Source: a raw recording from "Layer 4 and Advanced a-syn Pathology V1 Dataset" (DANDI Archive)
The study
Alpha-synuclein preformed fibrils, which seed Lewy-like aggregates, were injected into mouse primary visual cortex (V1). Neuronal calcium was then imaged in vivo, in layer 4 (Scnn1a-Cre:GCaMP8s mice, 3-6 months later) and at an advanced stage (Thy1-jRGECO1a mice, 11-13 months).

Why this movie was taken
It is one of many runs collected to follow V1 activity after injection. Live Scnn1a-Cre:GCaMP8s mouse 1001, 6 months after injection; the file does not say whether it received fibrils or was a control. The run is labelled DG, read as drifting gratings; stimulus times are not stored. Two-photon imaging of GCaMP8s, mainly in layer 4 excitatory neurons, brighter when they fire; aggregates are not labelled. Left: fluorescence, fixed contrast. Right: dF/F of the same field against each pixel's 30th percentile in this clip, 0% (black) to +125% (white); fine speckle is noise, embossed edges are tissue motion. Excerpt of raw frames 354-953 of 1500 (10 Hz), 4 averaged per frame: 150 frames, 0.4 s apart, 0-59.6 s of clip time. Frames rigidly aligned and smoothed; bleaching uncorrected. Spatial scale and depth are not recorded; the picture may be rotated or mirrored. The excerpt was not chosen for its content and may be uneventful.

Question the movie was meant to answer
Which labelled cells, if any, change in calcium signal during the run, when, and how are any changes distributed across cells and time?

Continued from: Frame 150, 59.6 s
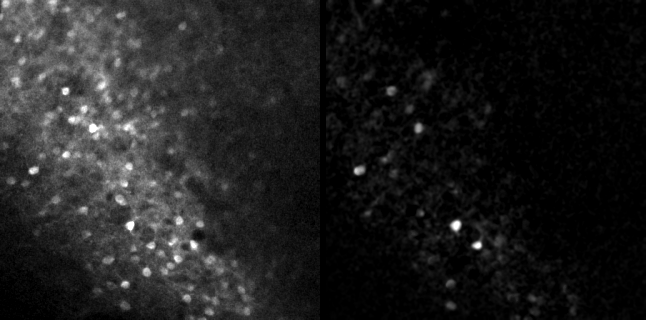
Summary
Layer 4 excitatory neurons of V1 receive thalamic input and pass it mainly to layer 2/3. Their spikes admit calcium, which GCaMP8s reports. Throughout this clip firing is sparse, and the active set keeps changing, although some cells return. A marginal soma and a close pair lead at 0 s, then other marginal cells take over by 3.6 s. A lower-band pair fires from 8.0 s. At 10.0-16.4 s the tissue sits in a displaced focal plane, so several apparent responses then are uncertain; an outlying neuron fires in it and stays strong after the plane returns, to about 20 s. About eight lower-band cells are active together at 24.0 s, before single members dominate around 29-35 s. Lower-band firing strengthens at 39.2 s and weakens by 44.8 s. Two neighbours then lead together at 47.2-48.4 s, and the same two do so again at 54.0-55.6 and 58.8-59.6 s. Neuropil calcium rises and falls between these episodes, probably from shared input mixed with tissue movement.

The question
The movie answers this partly. Many labelled layer 4 neurons change signal, but usually only about three are strong at once and rarely more than six, mainly along the band's margin and in its lower part. Responses last from a single 0.4 s frame to about 9 s. The lower-band somata at 39.2 s and the two leaders at 59.6 s show compact responses that stand clear of the diffuse signal in a stable plane. Cells overlap, notably at 24.0 s, but usually rise or decline separately. Cells that brighten only at 10.4-16.4 s, or at brief returns of that plane such as 21.6 s, may have moved into view, and weak changes around 51.2 s are also uncertain. Without stimulus times or treatment identity, neither grating responses nor fibril effects can be identified.

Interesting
1. Two neighbouring neurons reach the display ceiling together three times in the last 13 s, and their time courses are among the most similar of any two cells (correlation about 0.9, against a median near zero for neighbours). In the first two episodes the same one drops out first. They may share tuning or be connected. Recurrence is clear; coupling is a guess. Time-stamped gratings, noise correlations and paired recordings or targeted photostimulation could test it.

2. Somatic firing and neuropil calcium can separate: somata are strong while the field is quiet at 39.2 s, whereas diffuse signal rises with few strong somata at 51.2 s. This could mean subthreshold shared input in the second case. I am moderately sure of the dissociation but not its cause, given movement. Soma-targeted GCaMP, axonal or glutamate imaging and a calcium-independent reference channel, which would also expose focus shifts like that at 10.0-16.4 s, would help.

3. Some neurons stay active for several seconds, a few for 8-9 s, while neighbours respond briefly. They could differ in tuning, adaptation or excitability. The difference in duration is fairly secure where the plane is stable; its origin is unknown. Repeated gratings with electrophysiology, compared between fibril and control mice, could separate these.

